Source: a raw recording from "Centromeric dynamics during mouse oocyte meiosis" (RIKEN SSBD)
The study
Confocal time-lapses of mouse oocytes in meiosis, on SUMO, PIAS ligases (SUMO E3 ligases), Sgo2 and PP2A at centromeres, and on centromeric cohesion.

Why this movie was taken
It is one of several recordings of oocytes expressing a dominant-negative PIAS tethered to kinetochores through CENP-C. Here the linker is, by its name, a cleavable Rec8 fragment (Rec8f); a matching set uses a non-cleavable one, Rec8f(nc). Rec8 is the meiotic cohesin subunit cut by separase. The purpose of the comparison is inferred from the construct names. Left: fluorescence, maximum projection of 10 planes 2.6 µm apart; green is mNeonGreen on the fusion, magenta is H2B-mCherry (chromosomes). Right: transmitted light, middle plane only. 0.119 µm per pixel, field 30 µm. 160 frames about 5.85 min apart, 0 to 930.9 min; the stage at the first frame is not recorded. Three frames are missing and black. Jumps of the whole field are probably microscope re-centring. Images are smoothed, gamma 0.8, with one fixed contrast per channel, so a weak channel can show mostly background; bleaching is uncorrected. Depth is lost in the projection.

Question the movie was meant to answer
Where and when is the tethered fusion visible, does its signal change over time, and how do the chromosomes behave in an oocyte expressing it?

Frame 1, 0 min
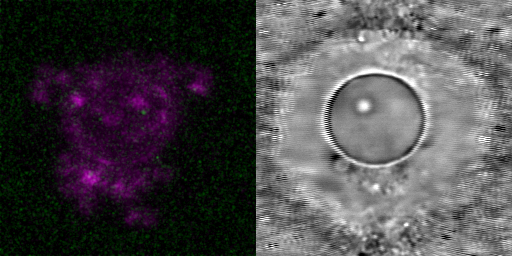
The cell is a mouse oocyte in prophase I arrest, with its nucleus, the germinal vesicle, still intact. Smooth nucleoplasm about 25 µm across is set off from granular cytoplasm, and the 11 µm sphere inside it is the nucleolus; the bright dot within is probably a nucleolar vacuole. H2B-mCherry shows uncondensed chromatin draped around the nucleolus and reaching outward in patches, with no separate bivalents yet.

Normally the envelope breaks down, 20 bivalents condense and a spindle aligns them. Separase then cuts Rec8 along the arms so that homologues part, while Sgo2-PP2A keeps centromeric Rec8 uncut, holding sister chromatids together until meiosis II. SUMO ligases of the PIAS family may help regulate this centromeric system.

Here CENP-C should carry a dominant-negative PIAS to kinetochores. The Rec8 fragment presumably lets separase release it at anaphase I, so inhibition would be confined to meiosis I; a loss of mNeonGreen from kinetochores would fit cleavage, depending on which side of the cut the tag lies.

For now the fusion is barely detectable: a few faint points, one beside a chromatin patch near the nucleolus, could be centromeres but scarcely exceed the noise. Little fusion may have accumulated yet, or dispersed chromatin and the fixed contrast may hide it.

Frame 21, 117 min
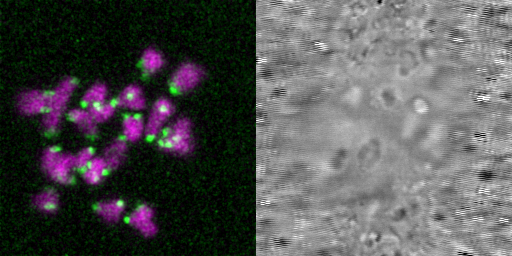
The oocyte has left prophase arrest and entered meiosis I. The nucleolus, intact at 41 min, has disassembled by 59 min. Nuclear envelope breakdown probably accompanies this, as usual when Cdk1 activates, although a faint, wrinkled outline around the clear nuclear area lasts to about 100 min, perhaps envelope remnants. H2B-mCherry chromatin first gathers into a thick tangle, then condenses into compact bodies, and by 117 min many bivalents stand apart, scattered without a plate: early prometaphase.

The fusion appears with this transition. mNeonGreen foci are first clear at 59 min and brighten by 76-100 min. Many lie at bivalent ends, some in pairs, as expected for kinetochores on telocentric mouse chromosomes, so CENP-C targeting works. The abrupt onset suggests that a cytoplasmic pool gained access or that M-phase kinetochores bind it better; continued translation and centromere compaction could add to the rise. The faint points at 0 min did not persist clearly and were probably noise.

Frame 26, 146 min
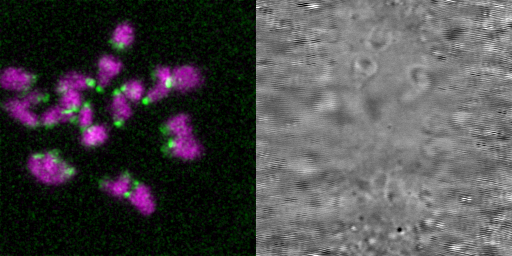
The oocyte remains in early prometaphase: its bivalents shift and regroup but form neither a plate nor a clear axis. Bivalents near the lower-left edge draw together into one compact group by 146 min, and two on the opposite side come to overlap, although projection can exaggerate such contacts.

Several outer bivalents keep their mNeonGreen-marked kinetochores toward the middle of the group and their arms outward. In other mouse oocytes, a microtubule ball forms among the chromosomes before the spindle becomes bipolar, and pushes arms outward while kinetochores make lateral contacts. That probably explains this arrangement and the local movements, but microtubules are not labelled. The smooth, granule-poor region around the chromosomes is compatible with an assembling spindle.

One central bivalent, from about 135 min, carries foci at both ends, as if its homologous kinetochores face apart; overlap with a neighbour could mimic this. Every kinetochore stays marked, but their summed signal slips to about 85% of its level at 117 min while H2B-mCherry holds steady. Separase is not expected to act yet, so bleaching or slow turnover of the fusion is the likelier cause.

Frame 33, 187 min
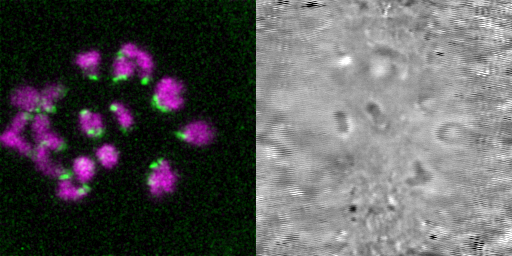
The oocyte is reorganising its bivalents from a scattered cluster into an incomplete ring, the arrangement known in mouse oocytes as the prometaphase belt [PMC12457643]. Between 152 and 164 min, bivalents on the right settle into an arc, and by 187 min the ring surrounds a sparsely occupied centre, while those on the left remain crowded.

Most outer bivalents point mNeonGreen-marked kinetochores inward and arms outward, and several taper toward the kinetochore. This fits kinetochores held near the surface of an unlabelled microtubule mass while arms are pushed away. The few bivalents projected inside the ring may lie above or below that mass. Foci at opposite ends of one inner bivalent at 187 min could mark homologues facing apart, but no common axis or plate has formed.

The central bivalent I described at 146 min was probably two overlapping: that mass resolves into a rod and a round body by 176 min. The fusion stays on kinetochores through the rearrangement, yet their summed signal keeps falling, to about 60% of its early-prometaphase peak, with H2B-mCherry unchanged. Bleaching or turnover could cause this; the movie cannot separate them.

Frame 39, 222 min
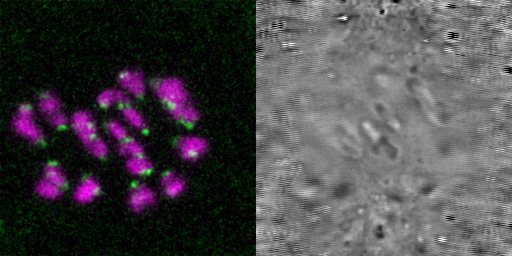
The bivalents are beginning to share an axis, which suggests that the unlabelled microtubule mass is becoming a bipolar spindle. The clearest case is a slender inner bivalent, with mNeonGreen-marked kinetochores at both ends from 193 min to 222 min. A shorter neighbour lies parallel to it by 205 min, also with foci at both ends. The crowded left-hand group then loosens, and by 217-222 min several of its bivalents tilt the same way.

Opposed kinetochores and rod-like shapes fit homologues being pulled toward opposite poles while arm cohesion still links them. This could come from lateral contacts during spindle elongation, so it does not prove stable end-on attachment. Some longer bodies are probably two bivalents overlapping end to end in projection.

Alignment remains partial: several peripheral bivalents are still compact, with kinetochores inward or sideways, and no plate has formed as bivalents now occupy the formerly sparse centre. The fusion stays on kinetochores, its summed signal still easing down, to about 55% of the peak, without any abrupt loss, and no homologues have clearly separated.

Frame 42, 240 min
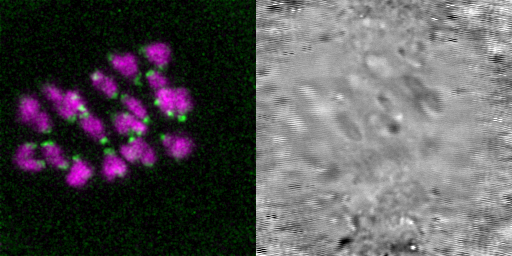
More bivalents are taking up the shared axis, so the unlabelled spindle is probably becoming more strongly bipolar. The slender inner bivalent keeps its tilt throughout, with mNeonGreen-marked kinetochores at both ends. By 240 min, a left-central bivalent has resolved from a longer mass as a parallel rod with foci at both ends, and one from the crowded lower-left group also has opposed foci. Resolution of these masses supports overlap as the reason some bodies looked unusually long, rather than separating homologues.

Several kinetochore foci project beyond the H2B-mCherry-rich body, as expected if pulling extends centromeric chromatin while arm cohesion resists. Inter-kinetochore distance cannot be judged reliably in projection, so stable end-on attachment remains unproven.

The bivalents spread in a broad band roughly across their common axis, but it is too deep for a metaphase plate. Compact bivalents at the lower and right edges still point kinetochores inward, probably not yet bioriented. The fusion remains tethered and its signal changes little over this short interval, at a little over half its early peak.

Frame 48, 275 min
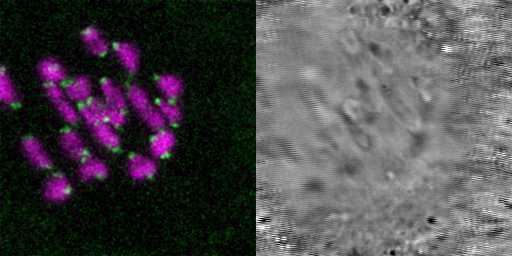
The spindle is probably gaining bipolar tension, because most bivalents now lie along one axis without yet congressing into a plate. By 252 min most rods are parallel, and through 275 min mNeonGreen-marked kinetochores cap opposite ends of many of them. The compact bivalent at the right edge, which pointed its kinetochores inward, shows foci on opposite sides from 246 min onward. This suggests a late biorientation, although rotation of the bivalent in depth could also reveal the second kinetochore.

Orientation is therefore running ahead of congression. The bivalents stay spread along the axis, the band does not narrow, and left-hand ones become more widely spaced, with one partly outside the field by 275 min. The lowest bivalent still keeps its foci on the side facing the group. Central bivalents cross and regroup, so the longest bodies could be two end to end rather than one stretched.

The fusion remains on kinetochores at about half its peak signal, fading slowly rather than being released at once, and no homologues clearly separate, as expected before separase activation.

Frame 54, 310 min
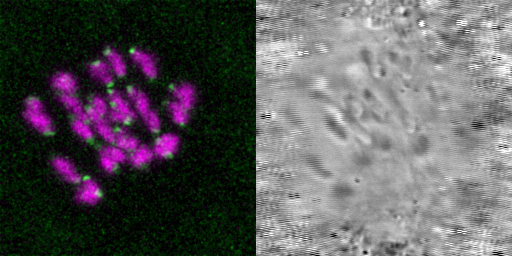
The oocyte is starting to congress its bivalents, though they still form a deep band rather than a plate. Along the shared axis the group shortens modestly, by roughly a fifth. Upper bivalents move in toward the centre, the far-left one draws closer to its neighbours, and the isolated lower bivalent has joined a row at the group's edge by 310 min. A strengthening bipolar spindle, through kinetochore pulling and polar ejection of the arms, probably drives this, although tilting of the group in depth could shorten its projection too.

The approach is not smooth. A gap opens left of centre at 287-293 min and closes by 299 min as bivalents slide back across it, so attachments and positions are probably still being adjusted. Parallel rods return with mNeonGreen foci at their ends, while the lowest bivalent stays compact, a focus on its side still suggesting incomplete biorientation.

Kinetochore signal continues its slow decline, to about 40% of its peak, while H2B-mCherry stays level. No homologues separate, so separase is an unlikely cause.

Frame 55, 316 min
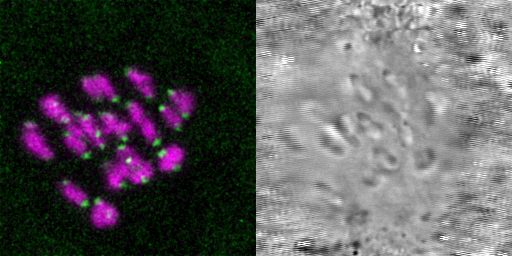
The oocyte is still adjusting its bivalents in prometaphase, and congression has paused. After allowing for a whole-field shift, the group is no shallower, and the outer bivalents appear turned a few degrees together. This would fit slight rotation of the spindle, or of the oocyte itself.

Within the group, the bivalents separate into clearer units. The continuous central mass splits across the shared axis, leaving a gap between the central rods and a lower cluster, with mNeonGreen-marked kinetochores facing each other across it. The right-hand mass resolves into two bivalents, while two upper ones now overlap. Unequal microtubule forces on individual bivalents probably drive this, although tilting in depth could contribute. The gap divides neighbours, not clearly homologues, so it is not evidence for anaphase.

The lowest bivalent remains compact, its clearest focus facing the group. The fusion stays on kinetochores, still without signs of release.

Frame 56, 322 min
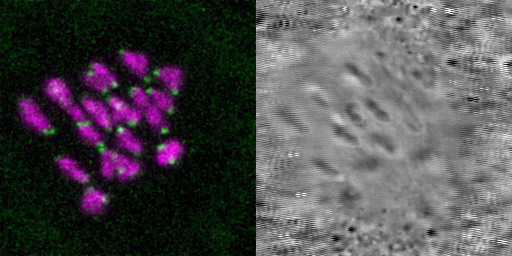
The oocyte is sorting its bivalents into a more orderly, parallel array, while congression still lags. The lower cluster I described at 316 min loosens: a rod with mNeonGreen-marked kinetochores near both ends now lies in the former gap, parallel to its neighbours. The crowded left-central mass also opens into distinct rods, confirming that the gap lay between neighbouring bivalents. Bipolar spindle forces probably drive this sliding and turning, although bivalents moving in depth could reveal rods that were previously overlapped.

One left-hand chain now has kinetochore foci at an internal junction, which fits two bivalents end to end better than one stretched bivalent. Paired foci there could be sister kinetochores of one homologue or foci from adjoining bivalents.

The compact lower and right bivalents have not become rods, and the group remains a deep band without a plate. The fusion stays on kinetochores, with no clear homologue separation or sign of release.

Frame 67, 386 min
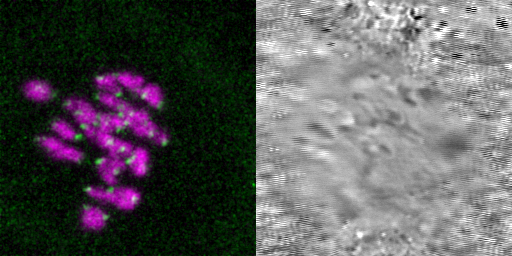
The spindle is now drawing most bivalents toward a shared equator, while one has been left behind. Leaving that one out, the group shortens along the common axis by roughly a quarter between 322 and 386 min, from about 17 to 13 µm, with little change across it, so it is more plate-like but still deep. Congression by kinetochore and arm forces probably drives this, although tilt and overlap in projection contribute.

The straggler was the outer member of the left-hand chain. It comes away from about 334 min, confirming that the chain was more than one bivalent, and by 363-386 min sits isolated toward one presumed pole. It looks compact, its clearest focus mostly facing the group, so it probably lacks stable biorientation. A lone unaligned bivalent can also occur in normal prometaphase, so this cannot be assigned to PIAS inhibition.

The lowest bivalent shows foci on opposite sides at 386 min, perhaps late biorientation, or rotation. The fusion remains on kinetochores, at about a third of its peak signal, and no homologues clearly separate.

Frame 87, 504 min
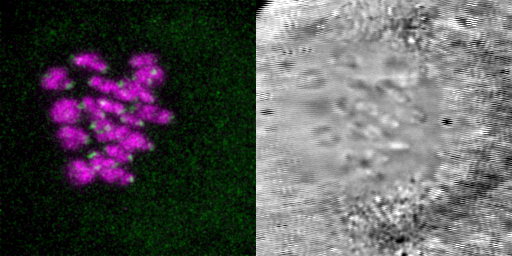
The spindle recovers its straggler and draws the whole set closer to an equator, but unevenly and without making a plate. From 398 min the outlying left-hand bivalent moves in and lies against the group's end by about 451 min. Meanwhile others are pulled out: a slender body stretches far to the left at 416-451 min, another stands apart on the right at about 433-468 min, and rods look longest around 445 min, as if under strong bipolar tension. By 463-504 min the whole set, nothing left out, is only about 13-14 µm deep along the axis, against 17 µm at 386 min, and about 16 µm across: still a deep band.

By 486-504 min rods look shorter, and several compact, rounded bivalents line the left edge, most with mNeonGreen-marked kinetochores facing inward. They probably lack stable biorientation and may have lost tension, although spindle tilt in depth could also shorten rods. PIAS inhibition could contribute, but no uninjected control is available.

In transmitted light, faint striations along the common axis at 427-463 min fit spindle fibres. What appears to be the oocyte's edge enters view near the group from about 474-486 min, suggesting spindle migration toward the cortex.

The fusion stays on kinetochores but has faded to about a fifth to a quarter of its peak signal, with H2B-mCherry undiminished. Sibling oocytes carrying the non-cleavable linker fade in the same way, so this decline does not require cleavage. There is no anaphase.

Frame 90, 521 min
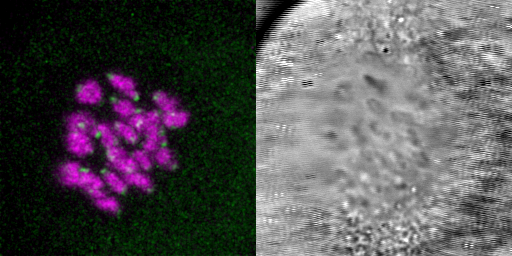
The spindle is probably turning as a unit while its bivalents remain short of a plate. From 504 to 521 min the rods' shared axis swings clockwise by roughly 20°, and the outer bivalents turn about the group's centre in the same direction. Rotation of the spindle or of the whole oocyte would do this. The group and the oocyte's edge shift by similar amounts, so this interval adds no evidence of migration toward the cortex.

Within the group, the crowded central and lower masses open into separate rods, several with mNeonGreen-marked kinetochores at both ends, so many bivalents still seem bioriented. The left-edge bodies stay rounded. The uppermost of these, whose kinetochore faced inward at 504 min, shows foci on opposite sides at 515 min, then most clearly an outward one at 521 min; it may be reorienting, or simply turning in depth.

The fusion's foci are distinct at 521 min, though they remain part of the long, slow fade. Nothing suggests a sudden release or homologue separation.

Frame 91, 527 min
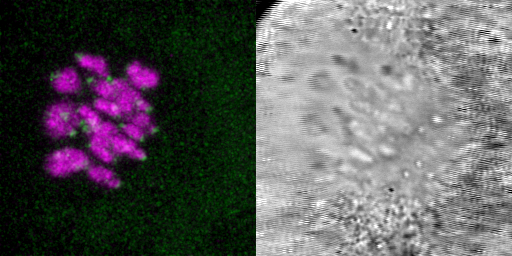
The spindle is probably rocking rather than turning steadily, because the clockwise rotation I described at 521 min has partly reversed. The rods' shared axis swings back by about 10°, and the outer bivalents move counterclockwise around the group's centre, beyond a whole-field shift that also carries the oocyte's edge and cytoplasmic granules.

The bivalents also pack closer: the paired bodies at the left and right edges each overlap into one broad body, and the lower-left cluster bunches up. Some of this is probably congression, but tilting in depth could produce the same overlap. The left-edge bodies stay rounded, set apart from parallel central rods, so the group is still no plate.

The uppermost left-edge bivalent keeps mNeonGreen foci on its outward side for a second frame, favouring a real reorientation over a passing turn, although a matching inward kinetochore cannot be assigned. Elsewhere the fusion remains on kinetochores, without release or clear homologue separation.

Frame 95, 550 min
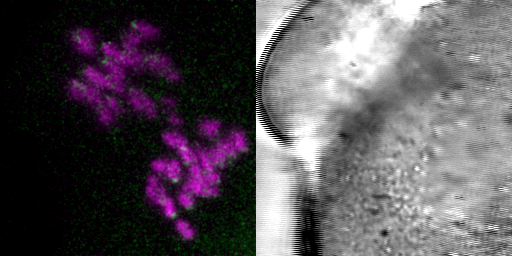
The oocyte has entered anaphase I and is beginning to extrude its first polar body. At 533-539 min the bivalents are still a deep group. By 544 min it breaks into many smaller bodies, apparently more than 20, some with paired lobes as expected of sister chromatids held together as a dyad. By 550 min two chromosome sets lie roughly 15 µm apart. Separase has therefore probably cut arm cohesin, letting the spindle pull homologues apart, although no tight plate had formed.

One set lies toward a bulge of the oocyte surface, with a notch at its base, where a polar body would form. This supports a spindle near the cortex. A few faint bodies between the sets could be laggards, or chromosomes overlapped in projection.

The fusion's kinetochore foci, already faded through seven hours of meiosis I, take a further step down from 539-550 min, leaving faint but visible points on both sets. That step fits cleavage of the Rec8 linker, but it is not specific: foci also drop at anaphase in sibling oocytes with the non-cleavable linker, and H2B-mCherry dims here too, so movement in depth and blur probably contribute.

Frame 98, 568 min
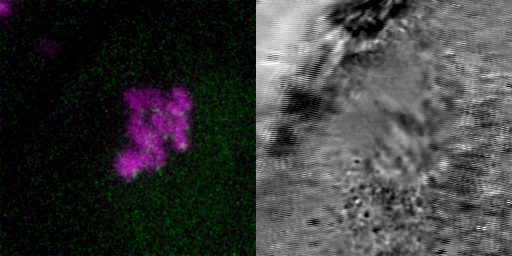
The oocyte is finishing anaphase I and cutting off its first polar body. By 556 min the two chromosome sets are at least about 23 µm apart, and a sharp boundary, probably the cleavage furrow, divides the bulge from the oocyte. Spindle elongation and outward growth of the bulge probably drive this rapid phase; later separation cannot be followed because the polar-body set leaves the field.

The retained dyads gather into a band across the segregation axis, then pack by 562-568 min into one mass with blurred individual outlines. They do not visibly decondense. This would fit the transition toward meiosis II, with a new spindle probably re-forming. Most bodies between the sets have cleared, but one faint body lingers near the boundary, probably ending on the polar-body side: a laggard or an outlying dyad.

Several kinetochore foci are still distinct at 556 min, so the fusion was not abruptly or completely lost; by 568 min only weak points remain. Gradual release is possible, but compaction and bleaching could contribute.

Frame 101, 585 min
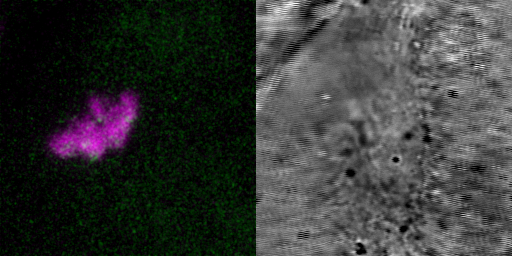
The oocyte is gathering its retained chromosomes at the inner end of the anaphase I spindle. From 568 to 585 min the H2B-mCherry mass thins by very roughly a third along the segregation axis but stays about 12 µm long across it, forming a crescent that is concave toward the polar body. An arm pointing toward the polar body shortens after 574 min, probably as trailing arms are drawn in. The chromatin stays condensed, with no sign of a nucleus, compatible with direct passage toward meiosis II.

Faint striations parallel to the segregation axis at 568-574 min later fade. They could be spindle fibres being dismantled, or may have left the focal plane.

Weak mNeonGreen foci persist, mostly along the convex, pole-facing edge, as expected of leading kinetochores. Some fusion therefore remains tethered, without further clear loss.

The faint lingering body lies beyond the boundary, on the polar-body side, supporting an outlying dyad there. It leaves view as the whole oocyte shifts.

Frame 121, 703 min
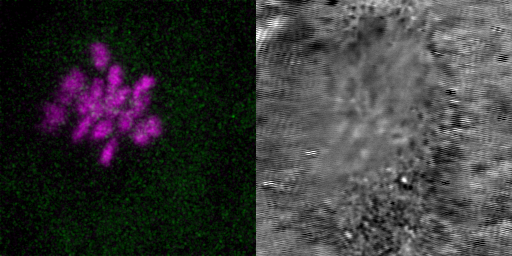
The oocyte has passed directly from meiosis I into meiosis II prometaphase, without visibly forming a nucleus. The retained chromosomes stay in a compact crescent to 626 min, lengthening modestly. By 644 min they come apart into distinct bodies, some V-shaped, as expected of dyads whose sister arms have parted but whose centromeres remain joined. They scatter by 662 min, then regroup by 685-703 min, many as short rods lying roughly parallel. The smooth, granule-poor zone around them fits a new spindle, which probably drives this reorganisation.

About 15-20 bodies are distinguishable at 703 min. This fits largely intact dyads and gives no clear sign of widespread sister separation, although overlap prevents a count. No plate has formed.

mNeonGreen foci remain on the convex edge to 626 min and along the central chain at 644 min, so some fusion outlasted anaphase I by about 100 min. Only a few points remain at 662 min, and none is convincing by 703 min. Delayed loss fits abrupt separase cleavage poorly; gradual release, bleaching or spreading in depth could explain it.

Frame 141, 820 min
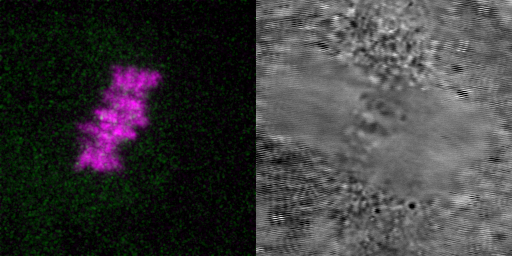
The oocyte has congressed its retained chromosomes into a metaphase II plate. From 703 to 744 min the scattered dyads become parallel rods, several two-lobed, as expected when sister kinetochores attach to opposite poles. Congression then gathers pace, especially after 785 min: the group narrows along the spindle axis from about 11-12 µm to roughly 6 µm by 820 min, while spanning about 13-14 µm across it.

A bipolar spindle probably drives this. The smooth, granule-poor zone extends on both sides of the plate, with faint fibre-like striations at 744-779 min. The chromosome axis also turns clockwise by roughly 80-90°, probably through spindle rotation, although tilting in depth could contribute.

This plate is clearly tighter than any grouping seen in meiosis I. It suggests that most sister centromeres stayed linked, allowing tension, and argues against widespread premature loss of centromeric cohesion; individual single chromatids could still be hidden. Only faint mNeonGreen specks overlie the chromatin, with no convincing kinetochore pattern, so fusion has not visibly reaccumulated.

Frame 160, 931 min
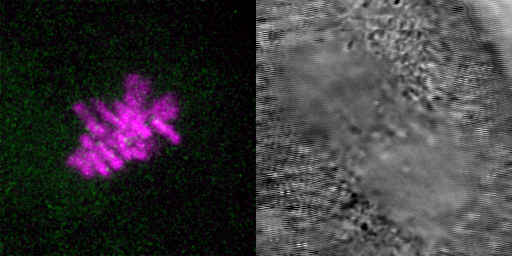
The oocyte is holding metaphase II without anaphase through the last frame, but its plate is not staying tight. From 820 to 931 min the group broadens from about 6 to 9-10 µm along the spindle axis, most of it by 880 min, while rods become distinct and stay parallel. Two-lobed bodies stand apart at 913 min, yet no two sets separate. This fits the normal metaphase II arrest awaiting fertilization. Loosening could reflect shifting attachments, weakened centromeric cohesion, light damage or tilt in depth; single chromatids cannot be excluded.

The plate turns a further 30° or so clockwise, with striations at 855-913 min along the same axis as the rods, supporting rotation of the spindle as a unit. The oocyte's edge enters view from about 850-860 min, leaving the spindle roughly parallel to it, as is usual for mouse metaphase II.

Faint mNeonGreen specks do not persist as kinetochore foci. Thus the fusion was brightest on kinetochores early in meiosis I, faded throughout it, stepped down at anaphase and was gone by about 660 min, while most chromosomes still formed an imperfect metaphase II array. Sibling oocytes with the non-cleavable linker also fade and drop at anaphase, so separase release is not demonstrated, and without uninjected controls neither is a PIAS effect.

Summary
The oocyte takes its chromosomes through meiosis I and stops in meiosis II. Arm cohesion holds homologues together as bivalents, while centromeric cohesion must outlast anaphase I to keep sisters paired. At 0 min the germinal vesicle is intact. By 59 min the nucleolus has disassembled, and by 117 min bivalents are condensed and scattered. They form a belt by 187 min, then increasingly share an axis from 222 to 275 min, as a probable bipolar spindle (microtubules are unlabelled) pulls homologous kinetochores apart. Congression is slow and uneven: a straggler sits apart at 386 min and rejoins by about 451 min, and the group is compact but still deep at 539 min. Homologues separate at 544-550 min, and a furrow probably cuts off the polar body by 556 min. Retained dyads pack into a crescent without visibly forming a nucleus, individualise by 644 min, and congress into a meiosis II plate by 820 min. That plate loosens but shows no anaphase by 931 min, compatible with normal arrest awaiting fertilization.

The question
The movie answers this partly. mNeonGreen marks kinetochores from 59 min and peaks near 117 min. Its summed signal then falls steadily, to about 60% at 187 min, half at 275 min, a third at 386 min and a fifth to a quarter at 504 min, while H2B-mCherry stays level. It steps down again at 539-556 min, persists weakly to about 644 min and is gone by about 660 min. Most of the loss therefore precedes anaphase. Three sibling oocytes with the non-cleavable linker show a similar slow fall and also drop at anaphase, so neither phase demonstrates separase cleavage; bleaching, turnover and depth remain possible. Chromosomes biorient incompletely, segregate (550 min), and largely align in meiosis II (820 min), arguing against widespread premature sister separation. Without uninjected controls or a chromosome count, no PIAS effect is established.

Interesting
1. Anaphase I began without a tight plate, whereas meiosis II formed one. The meiosis I checkpoint responds weakly to a few misaligned bivalents in mouse oocytes [PMC3898714], or kinetochore-bound fusion may hinder congression. The contrast is fairly certain, its cause is not. Test: compare control and catalytically inactive fusions, with labelled microtubules, Mad2 and securin.

2. The fusion faded through meiosis I, yet some outlasted anaphase I by about 100 min; foci also line the pole-facing edge after anaphase in a non-cleavable sibling. The name order puts mNeonGreen beyond the cut, so cleavage should release it. Bleaching or turnover may mask that release, or Sgo2-PP2A may protect the linker as it protects centromeric Rec8. The time course is well supported; these explanations are speculative. Test: image Rec8f and Rec8f(nc) sparsely around anaphase with depth correction, photobleach kinetochores to measure turnover, and remove Sgo2.

3. The meiosis II plate broadened from about 6 to 9-10 µm after 820 min, without anaphase. Loose late arrays also occur in siblings with either linker, so this is not special to the cleavable one. Centromeric cohesion may be weakening, or attachments shifting; tilt or light damage could also do this. Broadening is moderately certain, cohesion loss weakly supported. Test: image controls in 3D at lower light dose, then count chromatids and measure sister-kinetochore distances in spreads.

